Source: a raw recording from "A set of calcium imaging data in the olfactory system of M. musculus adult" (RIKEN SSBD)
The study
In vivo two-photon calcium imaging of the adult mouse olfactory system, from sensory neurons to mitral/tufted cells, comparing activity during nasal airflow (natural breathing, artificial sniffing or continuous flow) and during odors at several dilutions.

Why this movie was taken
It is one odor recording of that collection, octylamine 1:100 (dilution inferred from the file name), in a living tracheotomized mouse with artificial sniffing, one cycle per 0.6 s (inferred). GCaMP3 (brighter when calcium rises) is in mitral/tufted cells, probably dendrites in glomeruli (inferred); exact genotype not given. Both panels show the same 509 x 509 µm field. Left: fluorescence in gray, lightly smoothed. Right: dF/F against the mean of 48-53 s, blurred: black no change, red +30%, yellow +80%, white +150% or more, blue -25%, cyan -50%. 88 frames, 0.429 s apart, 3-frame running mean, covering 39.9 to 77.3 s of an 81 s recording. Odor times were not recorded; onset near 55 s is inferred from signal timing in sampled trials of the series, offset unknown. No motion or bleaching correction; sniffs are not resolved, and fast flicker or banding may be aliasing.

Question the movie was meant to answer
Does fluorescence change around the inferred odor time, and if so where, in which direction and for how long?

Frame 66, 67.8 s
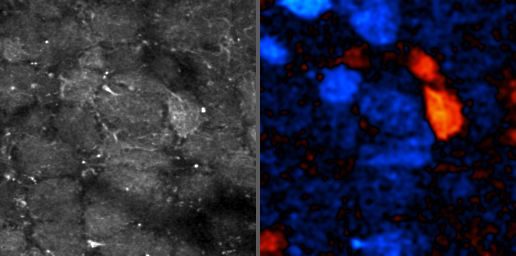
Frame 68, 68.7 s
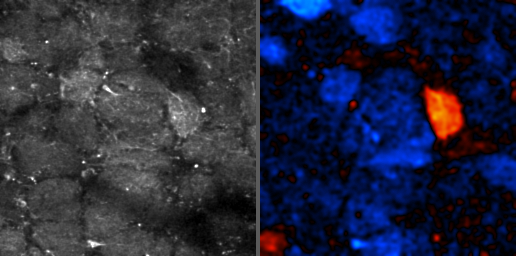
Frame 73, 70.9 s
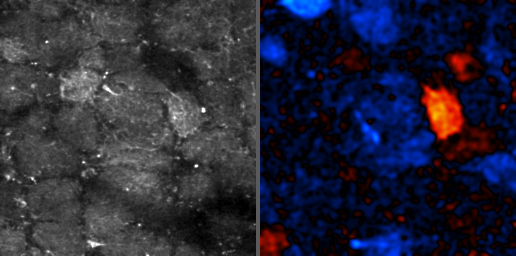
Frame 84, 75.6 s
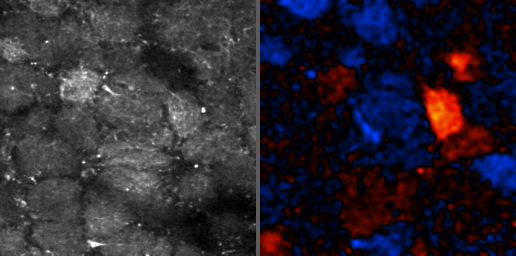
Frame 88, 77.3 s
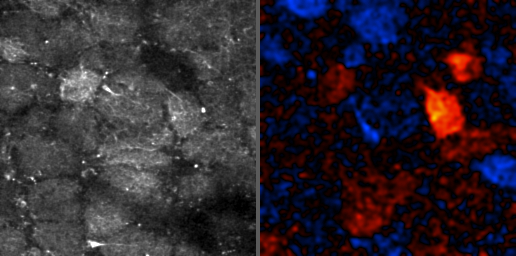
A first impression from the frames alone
Off responses in two groups that were not clearly excited during odor and flank the persistently excited oval glomerulus. The ring-like group is near or slightly below reference during odor. It appears at about 69.1-69.6 s, exceeds 20% at 70.9 s and reaches 30-35% by 77.3 s without visible decay. The lateral group is faintly raised at 58.8-59.7 s and near or slightly below reference at about 64-65 s, then rises to about 10% after the off step. Both start within about 1-2 s of offset and keep building as the early channels undershoot. Rebound from inhibition should usually peak and decay, so a sustained rise in excitability, late odorant reaching other receptors, or spread from the oval glomerulus deserves consideration. The ring group shows a dimmer spot inside it, which could be a cell body, a vessel or a region without responsive dendrites.

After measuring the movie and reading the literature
A glomerulus brightens only after odor ends
In one mouse's olfactory bulb, one small glomerulus that stayed close to its surroundings while the odor octylamine was present began to brighten within about two seconds of the odor apparently ending and was still bright some ten seconds later, in all three recorded trials; why it does so was not tested.

The tests that would reveal a cause could not be run: no airflow-only blank, dilution or duration series, other odor or sensory-axon movie was available. What follows is mainly a description.

One small glomerulus-sized group sits at the edge of a dark, vessel-like patch, above a strongly excited oval glomerulus. While octylamine is present it stays close to the background: within 1% of it at 56-60 s and 2-4% below it just before offset. Other groups fall steeply at about 67.2 s, which I infer is odor offset. The small group then rises, with background-corrected onsets of 68.7, 68.7 and 67.4 s (each uncertain by 0.43 s), to 36, 39 and 33% above reference at 75.6-77.3 s. That is 3 of 3 trials. Its outline came from trials 1 and 3, so trial 2 is an independent check. It is clearly still building at the end in 2 of 3 trials.

The lateral group does not support the first reader's claim as well. It ends 9-17% up, but it passes the same Off-only criteria in 1 of 3 trials, and not in this movie. In trial 2 it was excited early in the odor and had a spontaneous event as large as its late rise. Late rises also occur away from the oval.

For the ring, in-plane drift, clipping and light spreading from the oval do not explain the signal. A local axial change is unlikely but was not tested with a z-stack. The running mean blurs timing only, and the excerpt hides how the response ends. The dim spot is a static bright punctum.

The cause is untested. I favour release from inhibition in the bulb (about 0.45), over octylamine at a falling dose (about 0.3) or an airflow change (about 0.1). Little visible suppression preceded the rise, and more deeply suppressed tiles end lower (r = 0.40), which counts against simple rebound. But in absolute units a strongly suppressed glomerulus rises about three times as much as the ring, so rebound is neither shown nor refuted.

Off responses in mitral/tufted glomeruli are known: 2 Off and 28 On-plus-Off of 500 measurements (PMC8474650), and 2% of responding glomerular regions elsewhere (PMC3578271). What is left as possibly new is the slow, lasting build in one glomerulus of one field. The record holds no paper text, and the source paper, not found, may show it. I score it a repeatable new case of a known kind.

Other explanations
1. Falling or residual octylamine exciting receptors that were blocked or antagonised at high dose. For: slow build, persistence, and an oval glomerulus still +54 to +64% at the end. Against: nothing direct; untested. About 0.3.

2. Flow, pressure or humidity change at the odor valve acting on mechanosensitive input. For: the dataset studies airflow; no blank exists here. Against (inferred): a brief transient would not build over about 8 s, but a lasting change could. About 0.1.

3. Optical spread from the oval. Against (seen): in the 3-trial mean dF/F falls to -3% between oval and ring and to 5% between oval and lateral, and the ring has no excess over background at 56-60 s, when the oval is near its peak. Ruled out for the ring; the lateral group touches the oval, so a small edge contribution is possible. Diffusing transmitter was not tested. About 0.05.

4. Focus, motion or change in the vessel-like shadow. Against (seen): checks. No z-stack, so a local axial change is not fully excluded. About 0.05.

5. Spontaneous activity. Does not explain the ring (3 of 3, null maximum 9.2%); may contribute to the lateral amplitude in single trials. About 0.02 for the ring.

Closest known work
Nearest: PMC8474650 (opened in passages; its figures not seen). Two-photon glomerular mitral/tufted output: of 500 measurements 28 On+Off, 2 Off, 2 off-increase followed by suppression, 9 suppressed; complex types not seen in sensory input. Same: an Off signal in a mitral/tufted glomerulus. Left as possibly new: the slow build lasting about 10 s, for octylamine, repeated in 3 of 3 trials; the passages read give no Off time course, so even this may be shown there.

PMC3578271 (opened in passages): 3% of responding juxtaglomerular cells and 2% of 91 responding glomerular regions Off; Off latency follows odor duration. Same: rare, offset-locked. Differs: described as transient, mainly juxtaglomerular cells; duration was varied, which could not be done here.

PMC6397952 (opened in passages): some mitral/tufted cells respond to concentration decrements, on the scale of a sniff, not slow glomerular signals.

PMC8059884 (opened in passages): prolonged glutamate increases returning slowly after offset; resembles the oval, not the ring.

PMC7335155 (not opened, abstract only): antagonism in sensory neurons; background to rival 1.

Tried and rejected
- First ROI pass had a labelling bug (empty ring and oval, a two-pixel lateral ROI); fixed in a check.
- WITHDRAWN: my earlier use of "the ring rises more than the suppressed glomerulus" to refute proportional rebound. It fails in absolute units.
- WITHDRAWN: treating the lateral group as a confirmed second Off group; it meets strict criteria in 1 of 3 trials.
- Rejected with data for the ring: optical spread, in-plane drift, clipping, chance.
- Not claimed: a small bump in the oval at 69-71 s in trials 1 and 3, weaker in trial 2. Dependence on the oval's residual signal is untestable with three near-identical trials.
- Processing: the 3-frame running mean blurs onset by about 0.43 s but cannot create a 10 s rise. The 48-53 s reference without detector-offset subtraction affects percentages, not the sign; the gray panel shows the rise without any dF/F. The excerpt stops at 77.3 of 81 s, so the end of the response is unseen, and the last frame may carry an averaging-edge effect; windows were used. Gamma was undone assuming the stated 0.8, so absolute units are approximate.

